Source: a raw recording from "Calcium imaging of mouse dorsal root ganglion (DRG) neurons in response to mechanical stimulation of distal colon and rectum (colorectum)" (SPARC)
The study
The authors image dorsal root ganglia (DRG) of mice ex vivo, still connected to the colorectum, to characterise how its sensory neurons respond to mechanical and chemical stimuli and where they lie in thoracolumbar and lumbosacral ganglia.

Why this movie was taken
It is one of many recordings covering several ganglia, animals and stimuli, not chosen for what it shows. This is the T13 DRG of a male mouse, 20.7 weeks, zymosan group (treatment not detailed). VGLUT2 sensory neurons express GCaMP6f (brighter when calcium rises); only a small share serve the colon. The stimulus, inferred from the file name, is probably graded colorectal distension (steps from 15 to 60 mmHg); onset times are not recorded. Top: widefield fluorescence as deposited, reduced in size. Bottom: same field, aligned, each spot's rise over its baseline relative to its surroundings (black none, white 5%), lightly smoothed; it hides field-wide changes, and focus shifts, movement or debris can light it up. Rings or crescents when tissue shifts are probably dust. 175 frames, 0 to 34.8 s, one frame in 12 kept, so brief events can be missed. Scale not recorded; the record's pixel size and frame rate do not fit this file.

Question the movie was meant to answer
Does calcium change in any neurons of this ganglion during the recording, and if so where, when and for how long?

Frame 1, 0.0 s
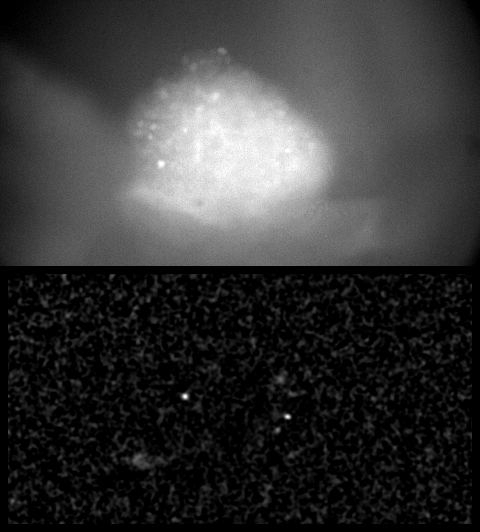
This T13 dorsal root ganglion is a packed cluster of sensory cell bodies. Each neuron's single axon splits, one branch running to peripheral tissue and the other to the spinal cord. Most T13 neurons serve skin, muscle or other organs; the few colonic ones are known to reach the gut mainly through the splanchnic nerves. If distension stretches their endings, mechanically gated channels depolarise them and spikes travel toward the ganglion. Spikes that invade the soma open voltage-gated calcium channels, and GCaMP6f brightens within a fraction of a second, then dims over about a second or more as calcium is cleared. The experiment asks which somata do this, and at what pressure.

Most neurons appear to be at rest, but two already carry raised calcium: two compact, soma-like spots, one in the interior and one toward the opposite flank, stand clearly above their own baselines, with a fainter spot beside the second. They may be firing spontaneously or recovering from earlier activity; with no stimulus timing, distension cannot be credited. The brightest soma in the raw image shows no matching rise, so its brightness is probably steady, from strong expression or chronically high calcium. The diffuse glow at the ganglion's edge is too broad for one cell and may be a focus or movement effect.

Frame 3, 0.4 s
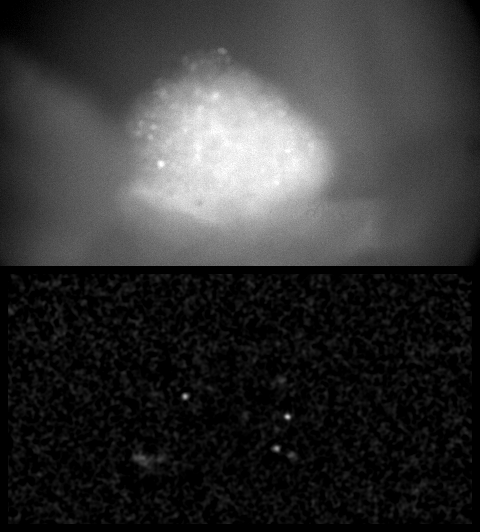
A new neuron is becoming active while the two that began the recording raised are recovering. Near the flank soma, on its side toward the ganglion's lower margin, a compact soma that was near baseline has brightened by 0.2 s and further by 0.4 s, and it now stands out in the raw image too. A less sharp source farther out does not rise with it: it already glows at about 1% and stays there, so it is not a partner in this burst and may be a deeper cell or out-of-focus light. A climb over a few tenths of a second fits GCaMP6f summing calcium from a short burst of spikes, with entry outpacing clearance.

The interior soma dims steadily, in the raw image as well, and the flank soma more slowly, while the faint spot beside it loses about half its rise, as expected when firing stops or slows and pumps and mitochondria take up calcium. That favours recovery from earlier activity over a fixed bright spot. The cells are out of step, which suggests independent, perhaps spontaneous firing, though staggered thresholds to a shared stimulus remain possible. The diffuse edge glow persists without resolving into a cell.

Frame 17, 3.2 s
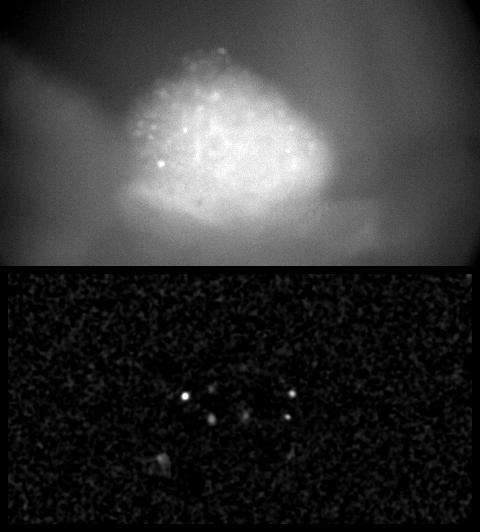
Activity is now passing among separate neurons, and several fire again. The interior soma falls to about a third of its starting rise by 0.8 to 1.0 s, then climbs from 1.2 s to its peak, near the top of the display range, by about 2.8 s and stands out in the raw image, where it is about 12% above its quiet level. A rise lasting over a second fits repeated spikes adding calcium faster than it is cleared, so its earlier fall was a pause between bouts.

The soma near the lower margin returns to baseline by about 2.4 s after a small second bump. The soma between it and the flank soma, the faint neighbour present at the start, rises again from 0.8 s, peaks near 1.8 s and is nearly gone by 3.2 s: roughly two-second transients, compatible with brief bursts. The flank soma brightens above its starting level by 1.6 s, then dims, suggesting renewed but waning firing. A further soma above it and a blurrier, probably deeper one in the interior have since risen.

This staggering still favours independent, ongoing discharge over a shared stimulus onset, without excluding differing thresholds. The edge glow fluctuates and briefly tightens, so deep, scattered neuronal signal may contribute.

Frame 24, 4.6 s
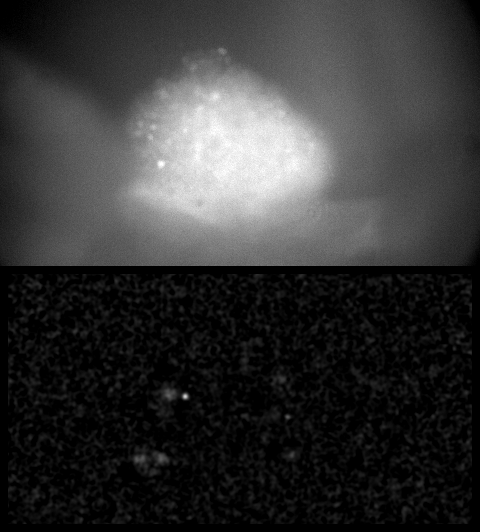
Most of the neurons active at 3.2 s are falling silent, while dimmer sources, probably deeper cells, take over. The interior soma stays near its peak until about 3.6 s, then dims, clearly still above baseline at 4.6 s. The upper flank soma and the two blurrier interior cells fade to near baseline within about a second, and the lower flank soma nearly does. These smooth declines fit calcium clearance after firing stops or slows. The cells began at different times, so their overlapping recovery need not mean that a stimulus ended.

Beside the interior soma, a broad patch rises from about 4.0 s as that soma dims, which argues against simple light spread from it; an out-of-focus neuron is likelier. The edge glow gains a second lobe from 3.4 s and becomes two roughly soma-sized peaks over a haze. Their separate onsets make a pure focus effect less likely than I first suggested and favour two or more deep neurons, though local movement remains possible.

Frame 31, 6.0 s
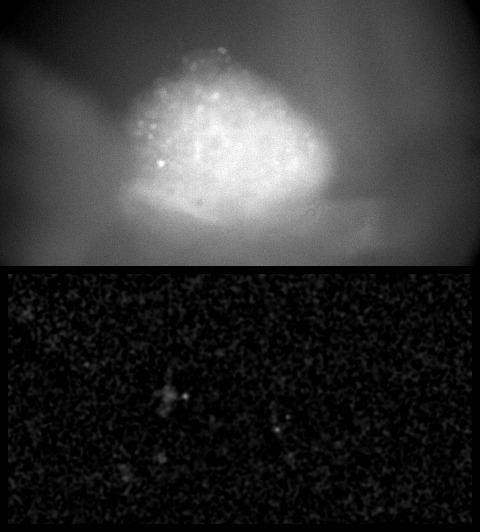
Two flank neurons fire again, one after the other, while the interior soma resumes its recovery. The upper flank soma, which had just fallen silent, brightens weakly by 5.0 s and is gone by 5.6 s, as the soma just below the lower flank soma rises. This second cell, already seen bursting near 1.8 s, remains raised at 6.0 s and also stands out in the raw image. Such short, offset transients at the same somata fit separate brief bursts, and so soon after neighbouring cells fell silent they argue against a common recovery.

The interior soma holds its calcium until about 5.2 s, then dims. A few late spikes probably offset clearance, which now dominates. The broad patch beside it persists and becomes irregular and elongated by 6.0 s, so it may combine several deep cells or include tissue movement.

The edge glow loses one peak while the other sharpens, then fades, and a new patch appears slightly farther out along the margin from 5.6 s. The whole ganglion then shifts abruptly at 5.8 to 6.0 s, by a small part of a soma's width, so local movement is now at least as likely there as deep neurons.

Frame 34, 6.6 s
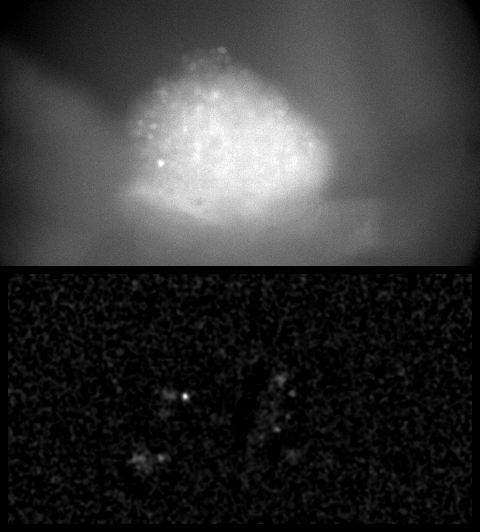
The interior soma has begun another bout of firing. Its calcium, still falling at 5.8 s, climbs in each frame from 6.2 s and makes the cell one of the clearest spots in the raw image by 6.6 s. A rise over about half a second fits a train of spikes outpacing clearance. Falling and rising repeatedly suggests bursting discharge, spontaneous or driven by a continuing input; the movie cannot tell which. The broad patch beside it fades meanwhile, further evidence that it is not that soma's scattered light.

The soma below the lower flank soma dims slightly and levels off, consistent with clearance met by a few spikes. From 6.2 s a long, diffuse band spreads across the flank with a dark strip alongside, just after the whole ganglion shifts, a pairing better explained by tissue movement or refocusing than by many neurons firing. Of two spots near the band's upper end, the more compact lies where the upper flank soma burst near 3.4 s, which favours weak firing in that cell; the other is uncertain. The edge patches strengthen at the same time, supporting movement there too. Gut motion or distension could tug the ganglion, but nothing here identifies the cause.

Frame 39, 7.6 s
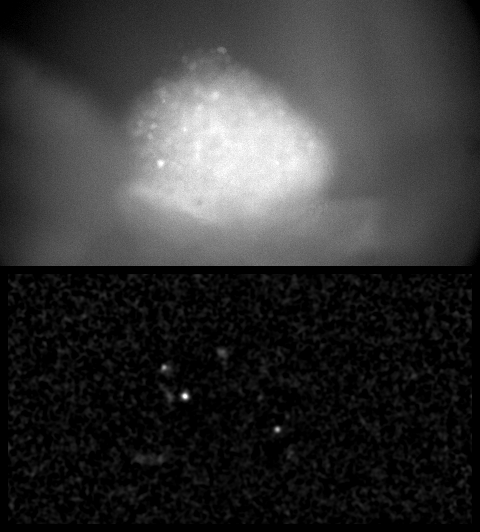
The interior soma sustains its new bout while a flank neuron and two sources in the ganglion's upper part become more active. The interior soma's calcium stays high throughout the second, so spikes probably keep arriving about as fast as calcium is cleared, though its raw rise is smaller than in its first bout.

The soma below the lower flank soma, which burst near 1.8 and 5.8 s and never quite reached baseline at 6.6 s, brightens again from about 7.0 s and is distinct in the raw image by 7.6 s. It strengthens as the band fades, so this is calcium entry in a cell that fires repeatedly rather than part of the tissue shift. Above the interior soma, on the opposite flank, a compact source builds gradually from about 6.8 s, and a blurrier one nearer the ganglion's upper margin flickers before standing out at 7.6 s. Both are probably neurons, though the second needs to persist.

The band and dark strip fade, faintly return, then vanish together, strengthening the case for reversible movement. The upper flank soma's weak signal also disappears by 7.2 s. The edge patches also weaken by 7.6 s.

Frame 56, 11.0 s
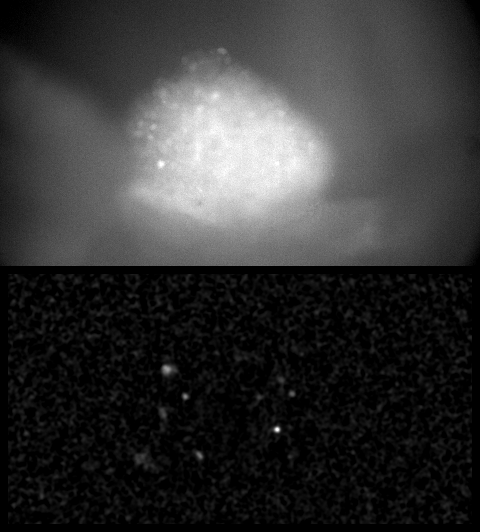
The flank soma has entered its longest bout so far, while the interior soma winds down. The flank cell's calcium climbs to the top of the display range by about 8.8 s and stays high to 11.0 s. GCaMP6f would dim visibly over that time without new entry, so spikes probably keep arriving. The interior soma holds until about 9.2 s, then fades but remains above baseline, consistent with slowing discharge and clearance. Their opposite courses again argue against one common drive.

Above the interior soma, the compact source peaks near 8.2 s and fades by 9.2 s; a broader, slightly offset one then builds to 11.0 s, probably a deeper neighbour. The source near the upper margin also peaks near 8.2 s and is gone by 9.8 s, a persistence that supports a neuron's brief burst.

Faint flank spots from 9.8 s suggest weak firing in further cells. An elongated spot near the lower margin from 10.4 s is unresolved. The edge patch brightens beside a dark area at 8.2 s, favouring movement there.

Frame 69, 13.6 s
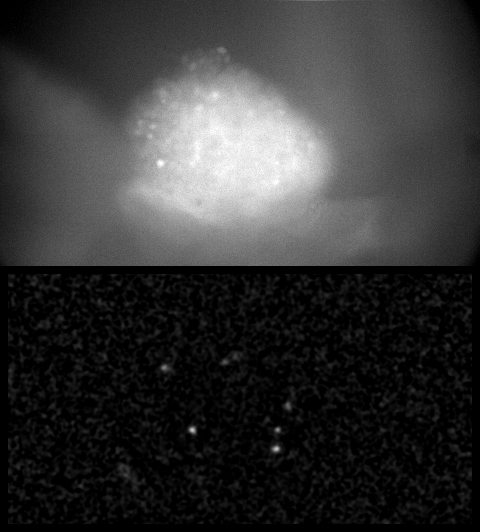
The flank soma's long bout ends and, within about a second, four other neurons begin to fire. The flank soma's calcium is still high at 11.4 s, falls by about 12.4 s and then levels off above baseline, as if a few spikes still offset clearance. The interior soma decays to near baseline by 12.4 s.

The elongated spot near the lower margin, unresolved earlier, now looks like a neuron's burst: it peaks at 11.8 s, stands out in the raw image, and fades by about 13.2 s. The source near the upper margin, which also fired near 8 s, and the upper flank soma are raised at 11.4 to 11.8 s and drop by 12.4 s. Their nearly shared fall may include a focus shift, because the tissue jolts between 11 and 13 s.

A soma between the interior soma and the lower margin starts to brighten about 12.4 s, and the lowest flank soma, which had burst near 0.4 s, about 12.8 s. A soma above the flank soma follows about 13.2 s, and an upper-margin soma beside the earlier source joins weakly by 13.4 s. All four brighten in the raw image too, which favours calcium entry over refocusing. Their closeness, just after the jolt, allows a shared input such as a distension step, but chance clustering is possible. The broad source above the interior soma dims and gives way to its compact neighbour by 13.6 s.

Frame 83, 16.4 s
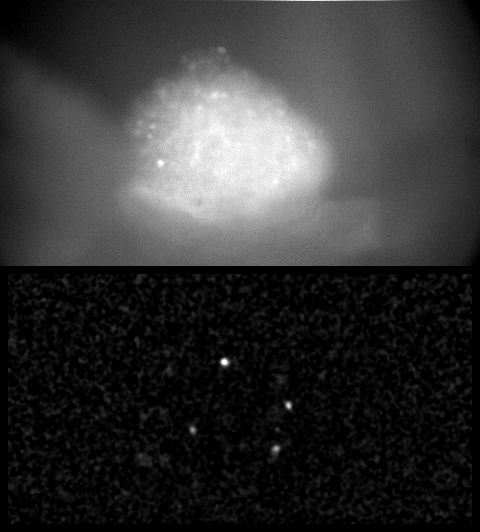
The upper-margin soma passes from a weak bout to a strong one as an interior neuron winds down and flank neurons keep up slower discharge. The soma between the interior soma and the lower margin finishes its climb by about 14.4 s, when it also stands out in the raw image, then dims from about 15.0 s but is still above baseline at 16.4 s. That slow decline suggests clearance slowed by a few late spikes. The upper-margin soma peaks weakly at 14.0 s beside a faint neighbour, making the signal look elongated, and both fade by about 15.0 s. The soma then lights again from 15.6 s and is near the top of the display range at 16.4 s, a strong burst.

Of three neighbouring flank somata, the uppermost brightens until about 15.0 s and holds. The middle one, the cell of the long bout that ended near 12 s, fires again from 14.2 s and fades by 16.0 s. The lowest stays raised. Their separate courses fit cell-specific firing.

The edge patch swells at 14.0 s beside dark areas, then shifts inward, again favouring movement. The neurons' changes outlast that shift.

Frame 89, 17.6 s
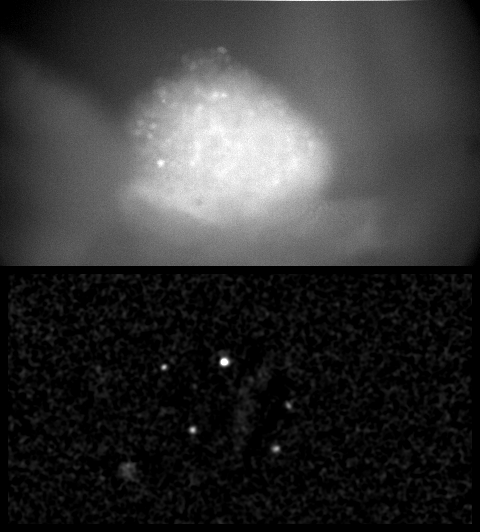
The neuron near the upper margin continues its strong burst while a cell on the opposite flank fires again. The upper-margin soma is at the top of the display range throughout, but its raw fluorescence still climbs to about 16% above its quiet level near 17.4 s, so spikes probably outpace clearance for most of this interval. On the opposite flank, the compact soma that peaked near 8 s and again near 13.6 s re-emerges by 17.2 s and strengthens in each frame to 17.6 s, a ramp that fits several spikes summing calcium.

The interior soma nearer the lower margin keeps dimming until about 17.0 s, then rebrightens, suggesting a second bout rather than simple recovery. It also looks sharper, so refocusing may add to its rise. The uppermost flank soma fades as its discharge probably slows, while the lowest holds, consistent with continued firing.

The edge patch disappears by 16.8 s and returns farther out from 17.0 s, and a diffuse band with a dark strip alongside appears at 17.6 s. Both point to another tissue shift; the opposite-flank soma's rise precedes the clear band, favouring real calcium entry.

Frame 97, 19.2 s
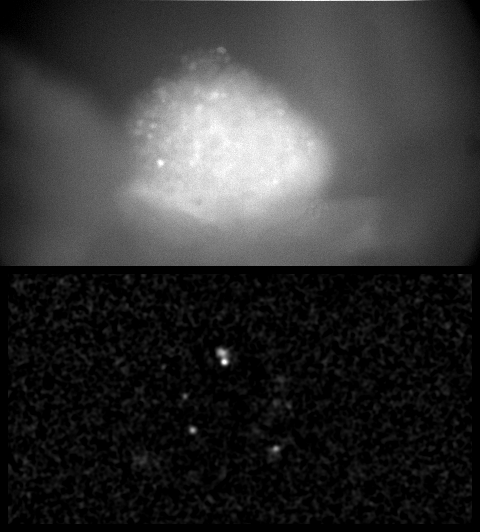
The upper-margin soma's calcium falls by about half while the source beside it fires again. The soma's raw rise peaks near 17.4 s at about 16%, is near 8% by 18.8 s and then levels off, so firing slows but probably does not stop; the panel's display limit hides much of that fall. Just on its outer side, toward the margin, the broader source that fired near 8 and 11.6 s returns from 18.6 s and is strong by 19.0 s. It fired before without the upper-margin soma's strong burst, so it is a separate, probably slightly deeper cell and not scattered light. Contact need not mean coupling, and this one overlap cannot show it.

The soma on the opposite flank peaks near 17.8 s and dims to a faint signal by 19.0 s, as clearance follows a brief burst. The diffuse band and edge patch vanish together by 18.2 s, again fitting reversible movement. The opposite-flank soma and the interior soma near the lower margin outlast them, so refocusing alone cannot explain either signal. That lower-margin soma dims only modestly, and the lowest flank soma dips and partly recovers, consistent with continuing low-rate discharge. The original interior soma, quiet since about 13 s, fires again weakly near 19.0 s.

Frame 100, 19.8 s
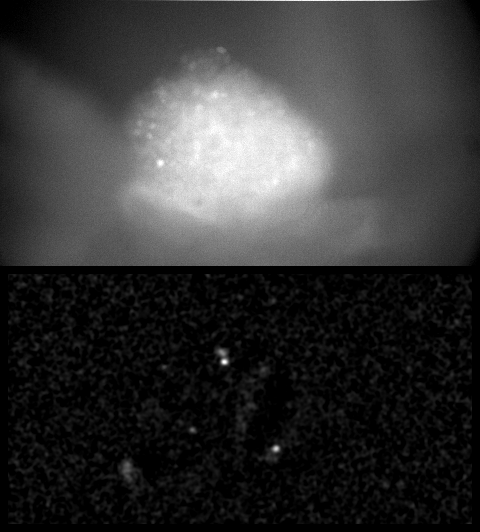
The neuron beside the upper-margin soma is already winding down, while the lowest flank soma picks up again. The companion cell fades gradually from 19.2 to 19.8 s, consistent with calcium clearance after a brief burst. The upper-margin soma declines only slowly, from about 8% to 7% in the raw image, so some spikes probably still sustain it. Their separate courses further support two cells.

The interior soma near the lower margin dims as its second bout ends, and the original interior soma above it loses its weak signal by about 19.6 s, so its renewed discharge was brief. The lowest flank soma brightens and sharpens by 19.8 s. That suggests renewed firing, though refocusing may contribute because the whole ganglion jumps back at 19.0 to 19.2 s: a diffuse band appears at 19.4 s, vanishes, then returns at 19.8 s with its dark strip on the opposite side, as back-and-forth motion would produce. The edge patch meanwhile strengthens and shifts outward.

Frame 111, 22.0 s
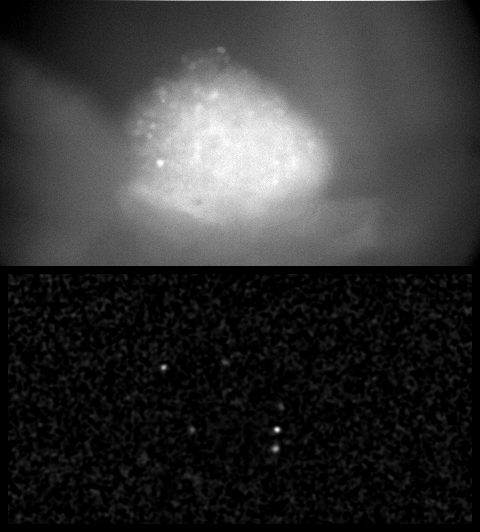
The upper-margin soma's strong bout winds down as firing shifts back to the flanks. Its calcium drops to about a quarter of its peak by 20.2 s, holds there for about a second, then falls to a weak residual by 22.0 s; its companion is gone by about 20.8 s. The pause in that decline suggests a few late spikes before clearance dominates.

On the flank, the lowest soma peaks at about 20.2 to 20.8 s, then dims; its middle neighbour, which fired its long bout from 7 to 12 s, is faint at 20.2 s and ramps to a strong peak by 22.0 s, probably through a spike train outpacing clearance. Neighbours moving oppositely are hard to explain by refocusing. A weaker signal appears above them at 22.0 s.

On the opposite flank, the soma that burst near 17.8 s is faint until 21.2 s, apart from a small bump near 20.6 s, then strengthens and stands out in the raw image. The interior soma near the lower margin fades, then weakly returns.

The band flickers until 20.8 s and the edge patch is nearly gone by 22.0 s, yet these somata remain raised, favouring calcium over movement.

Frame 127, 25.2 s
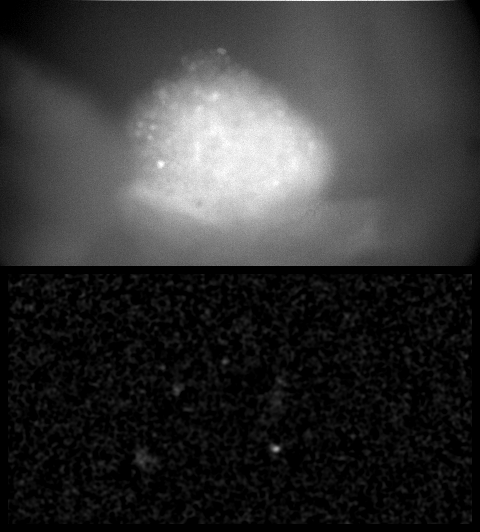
The middle flank soma and the soma on the opposite flank recover while two other neurons renew their firing and then wind down. The middle soma loses calcium from 22.6 s and is close to baseline by 23.6 s, and the opposite-flank soma follows much the same course. Declines of about 1.5 s fit clearance after firing stops. The interior soma near the lower margin instead brightens to about 23.0 s, then fades into the background by 25.2 s, a brief further bout. The lowest flank soma climbs from 22.6 s, peaks near 23.6 s, and dims slowly but remains raised, so some spikes probably continue.

The upper-margin soma shows only weak signal with a small bump at 24.6 s, at most a few spikes. A fuzzy spot inward of the opposite flank at 25.2 s is unresolved.

The edge patch swells beside a dark area, nearly vanishes, then returns, while the flank band's dark strip switches sides, again fitting back-and-forth tissue motion. The somata do not follow that timing.

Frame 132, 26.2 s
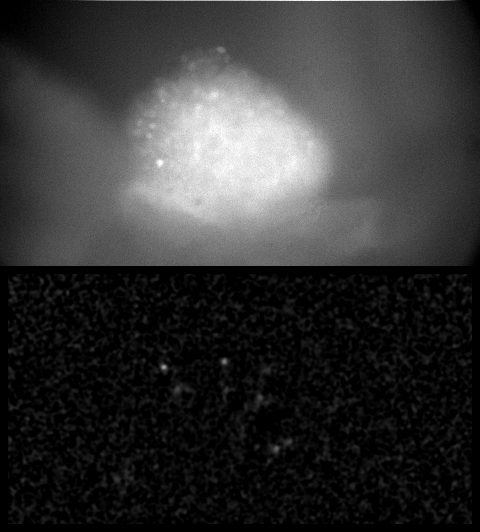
Firing returns to two neurons on the upper side of the ganglion while the lowest flank soma recovers. The soma on the opposite flank, which also burst near 8, 17.8 and 22 s, climbs from a faint trace at 25.2 s to a compact spot by about 25.8 s, continues slightly, and is visible in the raw image at 26.2 s. The upper-margin soma, whose small bump peaked near 24.8 s, rises again gently until about 26.0 s. Both ramps fit a few spikes summing calcium. Their overlap permits shared input but does not show it.

The lowest flank soma keeps dimming as clearance overtakes entry, and a faint source appears from 26.0 s on its outer side, away from the middle soma, which stays at baseline; it may be another weakly active cell or local movement. The fuzzy interior spot persists, making a deep, weakly active neuron more likely.

The whole ganglion makes its largest jump between 25.4 and 25.6 s, as the opposite-flank soma climbs, and the edge patch then fades outward while the band shrinks beside a dark area. Refocusing could therefore add to that soma's rise, but it keeps its calcium after the tissue settles, at a site where it has fired without such a jump.

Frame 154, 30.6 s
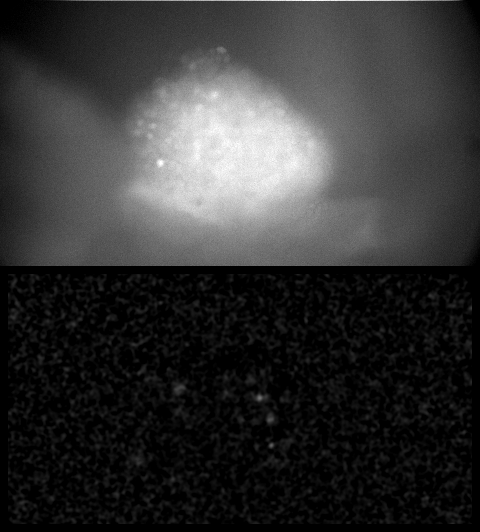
Firing passes from the soma on the opposite flank back to the main flank. The opposite-flank soma brightens until about 27.6 s, is dimmer at 28.4 s and near baseline by 29.2 s, so this bout outlasted 2 s before clearance took over. The upper-margin soma, raised alongside it at 26.2 s, is already lost by 27.0 s. Their different durations weaken the case for shared input.

Two brief bursts fall within this time. A small soma inward of the lowest flank soma flashes near 26.6 s, and the upper flank soma, which last fired clearly near 11.6 s, rises from 27.4 s, peaks at 28.0 s and is gone by about 28.8 s, in the raw image as well.

On the inner side of the flank, a compact soma emerges from the diffuse band by 28.4 s, sharpens by 29.8 s and persists at 30.6 s. It stays raised while the edge patch swells beside a dark area and then almost vanishes, which favours calcium entry over movement; the same site was weakly active near 10.4 s. A softer neighbour below it appears at 30.6 s. The lowest flank soma has faded by 27.6 s, and a small spot from 29.8 s lies clearly to its inner side, so it is probably another cell.

The fuzzy interior source persists, briefly sharpening at 29.8 s, consistent with a deep neuron discharging weakly.

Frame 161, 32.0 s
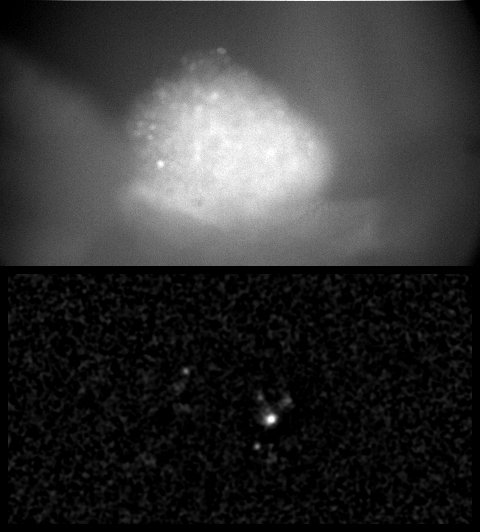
The softer neighbour seen at 30.6 s on the inner flank has become the most active neuron in the ganglion. Its calcium climbs from 30.6 s to near the top of the display range by about 31.6 s, stays there to 32.0 s, and makes the soma stand out in the raw image, about 7% above its quiet level. A ramp of roughly a second fits a spike train outpacing clearance. The compact soma above it holds until about 31.4 s and only then dims, so the two are not following one drive or one focus change.

A weaker source on its outer side, present from 31.2 s, is probably another neuron beginning to fire. Toward the lower margin, the small soma that flashed near 26.6 s brightens again by 31.0 s as the spot beside it fades. Next to the fuzzy interior source, a compact soma emerges by 31.6 s and brightens while that source weakens.

The ganglion jumps again at about 30.8 s, and the edge patch swells beside a dark area, then vanishes by 32.0 s, again fitting movement. Several somata rise soon after that jump, so a shared tug or input is possible, but their later courses differ and the main soma keeps climbing once the jump is over.

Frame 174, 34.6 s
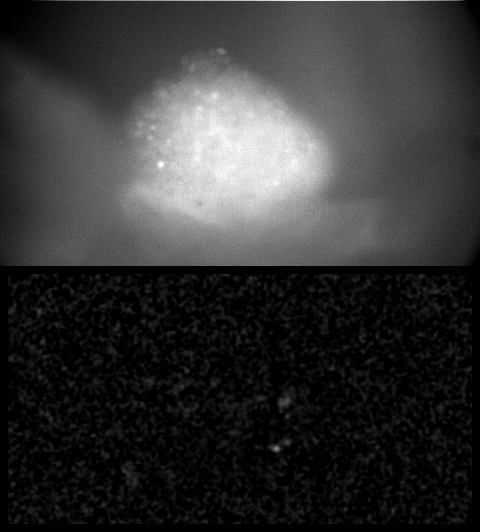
The most active inner-flank neuron has stopped firing, or nearly so, and cleared its calcium, while somata active earlier fire weakly again. Its signal is still strong at 32.4 s, falls through 33.2 s, and is almost lost by 34.0 s; the soma no longer stands out in the raw image. That decline of under two seconds fits pumps and buffers removing calcium after a spike train. The broader source on its outer side outlasts it, supporting a separate, probably deeper neuron rather than scattered light.

Toward the lower margin, the small soma fades as the lowest flank soma, silent since about 28 s, rises abruptly from 32.4 s, persists and becomes the clearest spot by 34.2 to 34.6 s, probably through low-rate firing. The flank soma that began the recording raised brightens weakly from about 32.6 s and peaks near 33.8 s, its first activity in over 20 s. The opposite-flank soma and the one near the lower margin that burst at 11.8 s also show brief, weak rises near 32.6 s. The compact interior soma dims by 33.2 s, briefly returns at 33.8 s, and is gone by 34.6 s, as if it fired a few more spikes.

The edge patch swells from 32.8 s and fades without matching these cells' timing, so movement remains its likelier source. Near the recording's end, firing is still staggered, favouring ongoing independent discharge over one identifiable stimulus response.

